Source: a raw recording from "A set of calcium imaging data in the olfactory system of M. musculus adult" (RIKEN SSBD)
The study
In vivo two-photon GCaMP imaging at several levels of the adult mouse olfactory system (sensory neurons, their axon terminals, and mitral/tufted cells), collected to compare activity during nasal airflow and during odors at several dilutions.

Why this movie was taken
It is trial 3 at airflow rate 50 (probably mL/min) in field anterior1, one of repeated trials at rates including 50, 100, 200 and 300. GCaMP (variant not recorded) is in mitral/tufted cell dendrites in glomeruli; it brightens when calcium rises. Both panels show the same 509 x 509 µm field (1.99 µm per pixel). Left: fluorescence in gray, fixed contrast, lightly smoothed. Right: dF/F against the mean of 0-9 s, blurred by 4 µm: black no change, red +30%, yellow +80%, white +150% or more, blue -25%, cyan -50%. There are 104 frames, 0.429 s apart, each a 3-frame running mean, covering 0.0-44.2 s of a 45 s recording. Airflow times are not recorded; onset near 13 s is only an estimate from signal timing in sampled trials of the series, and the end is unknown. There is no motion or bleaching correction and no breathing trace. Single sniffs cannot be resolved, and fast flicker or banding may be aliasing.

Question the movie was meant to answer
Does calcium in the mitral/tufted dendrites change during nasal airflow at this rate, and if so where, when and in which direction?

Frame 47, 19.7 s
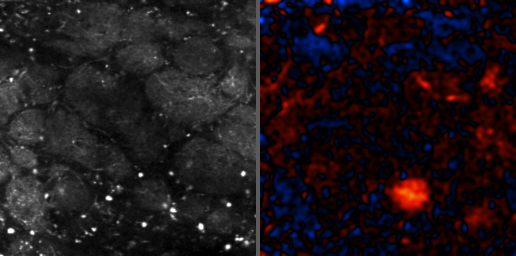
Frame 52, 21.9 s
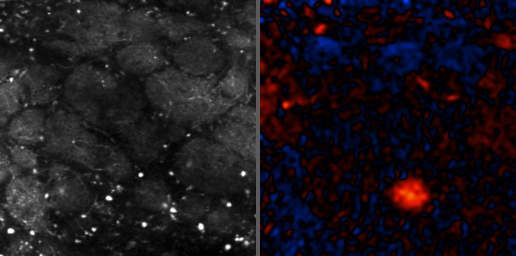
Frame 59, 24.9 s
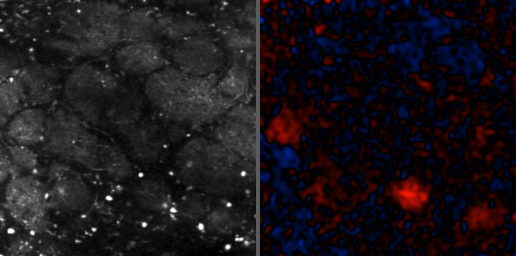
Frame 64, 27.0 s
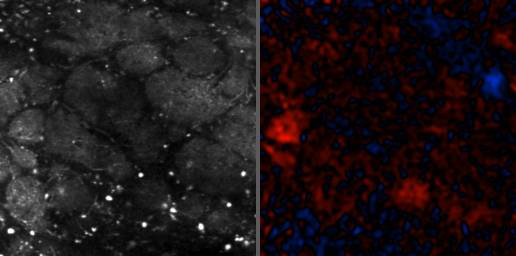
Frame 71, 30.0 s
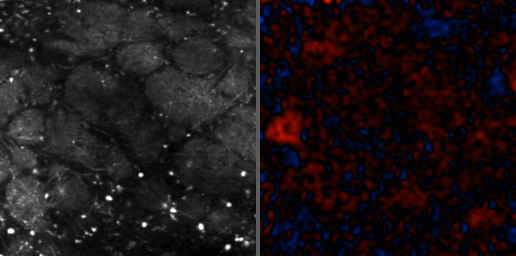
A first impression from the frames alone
A hidden second transition at about 24-27 s: several glomeruli change state together in different directions, with no shared response. Seen: within about 3 s, a glomerulus nearly silent at onset rises, the long-suppressed dim tissue returns to its mean and goes above it, and several slightly low glomeruli recover. The persistent glomerulus declines faster, the last bright dendrites fade out, and the compact glomerulus drops below baseline. Each change is small (about 5-20%), but their clustering is not explained by slow decay of the first response. Inference: airflow may have continued until about 23 s after most tufts had adapted, so its end would appear as a mosaic of rises, falls and releases. The notes' rate-300 trial, in which the large response collapses at about 22-24.5 s, supports this. A shift in breathing or arousal is the main alternative.

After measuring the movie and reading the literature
Some smell relays respond when airflow apparently stops
In all six recordings of one patch of a mouse's smell centre, a relay that had barely responded to air entering the nose lit up about ten seconds later, just when the air probably stopped, while other relays changed in other directions.

Whether air really stopped at about 23 s cannot be settled here. There is no flow log, duration was never varied, and breathing was not recorded. What can be settled is that a second, quieter event exists.

Most mitral/tufted tufts in this field answer weak nasal airflow (rate 50) with a burst that is over within about five seconds. Later, a rounded glomerulus at the left edge, which had barely responded at onset, climbs by about 21%. This happens in 4 of 4 trials at rate 50 and in 6 of 6 movies overall, always by more than any step in the quiet parts of the same trace. A dim region held about 15-20% below its mean is released in 5 of 6. The long-bright glomerulus falls faster in 5 of 6.

These changes cluster. The four trials agree best on the spatial pattern of change at 23.6 s. Random time shifts rarely match that (p = 0.004), and it survives removing the two most obvious regions (p = 0.02). Of 102 small blocks rising in every trial, 68 lie elsewhere. The image moves under half a pixel, bright spots are steady to about 1%, and the three-frame averaging smears time by only 0.4 s. Processing could not have made the event.

Several items on the first reader's list do not hold. The bright dendrites fade mainly before 23 s. The two small glomeruli fluctuate as much by themselves (0 of 4 trials each), the top oval passes in 2 of 4, and the compact glomerulus falls at variable times.

The stronger flows, one movie each, suggest the clock. At 100 and 300 many tufts stay active and collapse between 22.7 and 24.9 s, while the rounded glomerulus rises. That is most simply the end of a ten-second flow. The map of activity afterwards resembles that at rate 50 (r 0.77 and 0.72). Some findings sit less comfortably. At 300 the dim region dips instead and the long-bright glomerulus rises, and individual break times scatter (20.7 s in one trial).

The best account is a glomerulus-specific response to flow offset. Its cause is untested: loss of flow, breathing returning, ambient odor, or released inhibition. A fixed delay after onset is also still possible.

Excitation at odor offset is known in juxtaglomerular neurons (PMC3578271), and deodorized airflow alters a subset of mitral/tufted cells in rat (PMC3027679). What remains as new is mixed-direction offset responses to airflow in mitral/tufted tufts, in one field of presumably one mouse. The probable source paper (Iwata et al. 2017) was unavailable and may show it.

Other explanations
1. Nasal breathing or sniffing changing as flow ends, or ambient odor reaching the nose: fits the timing and selectivity, and is itself a result of offset. Not testable here. About 30%.
2. A slow wave at a fixed delay of about 10 s after onset: not testable, since duration never varies. Against it, the coincidence with collapse of sustained responses in 2/2 higher-rate movies. About 12%.
3. Spontaneous arousal or breathing shift unrelated to flow: against it, the rise in 6/6 movies at the same time and p = 0.004 by time shifting. About 3%.
4. Slow decay or recovery from the onset response: explains the dendrites and part of the compact and persistent glomeruli; not the rounded glomerulus (6/6 rises). As the whole account, under 5%.
5. Drift, focus, bleaching or scaling: under 2%. The 3-frame running mean can smear timing by about 0.4 s but cannot make a rise lasting several seconds. The dF/F baseline and detector offset scale amplitude, not time course. Regions are from the full field, not an excerpt. Single-plane imaging could mix out-of-plane light into dim regions.

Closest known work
Nearest opened: PMC3578271 (passages): juxtaglomerular neurons with calcium OFF responses in mouse bulb, latency following odor duration. Same: excitation at offset in the glomerular layer. Differs: odor, cell bodies, duration varied. What is left as new: airflow without a recorded odor, mitral/tufted tufts, mixed directions across glomeruli.
PMC3027679 (passages): rat mitral/tufted units with deodorized airflow on or off, 12 of 45 sensitive. Same: flow alone changes bulb output in a subset. Differs: compares states; passages read describe no glomerular offset response.
PMC8059884 (passages): diverse odor-evoked glutamate dynamics, including prolonged increases after odor offset. Differs: odor, glutamate.
PMC11908152 (passages): excitation drives suppression in other mitral/tufted glomeruli. Differs: odor, no airflow offset in passages read.
PMC7378796 (passages): sniff-locking and mechanosensation background.
PMC7335155 (passages): only a reference to related work; not informative.
Iwata 2017: not available, not read.

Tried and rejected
Curvature maps agreed only weakly between trials at 22-28 s (r about 0.1-0.25). Two-line fits for the top oval lock onto the end of the first decay (19 s), and one for the rounded glomerulus at 100 did too (19.8 s, fit from 17.5 s); refitted from 19.5 s it gives 24.9 s with only a small slope change (0.039 to 0.061/s). In 50_4 its slope change is also modest (0.036 to 0.072/s). The small lower-right glomerulus was dropped from the rate-50 effect: it is raised on average but its step is 0/4 beyond its own fluctuations. The lower-left rounded glomerulus releases at 300 and 100 but not consistently at 50. A lag of the dim tissue behind the rounded glomerulus (24.7 against 23.5 s) is not treated as established. Increase with flow rate is not claimed: one trial each at 100 and 300.

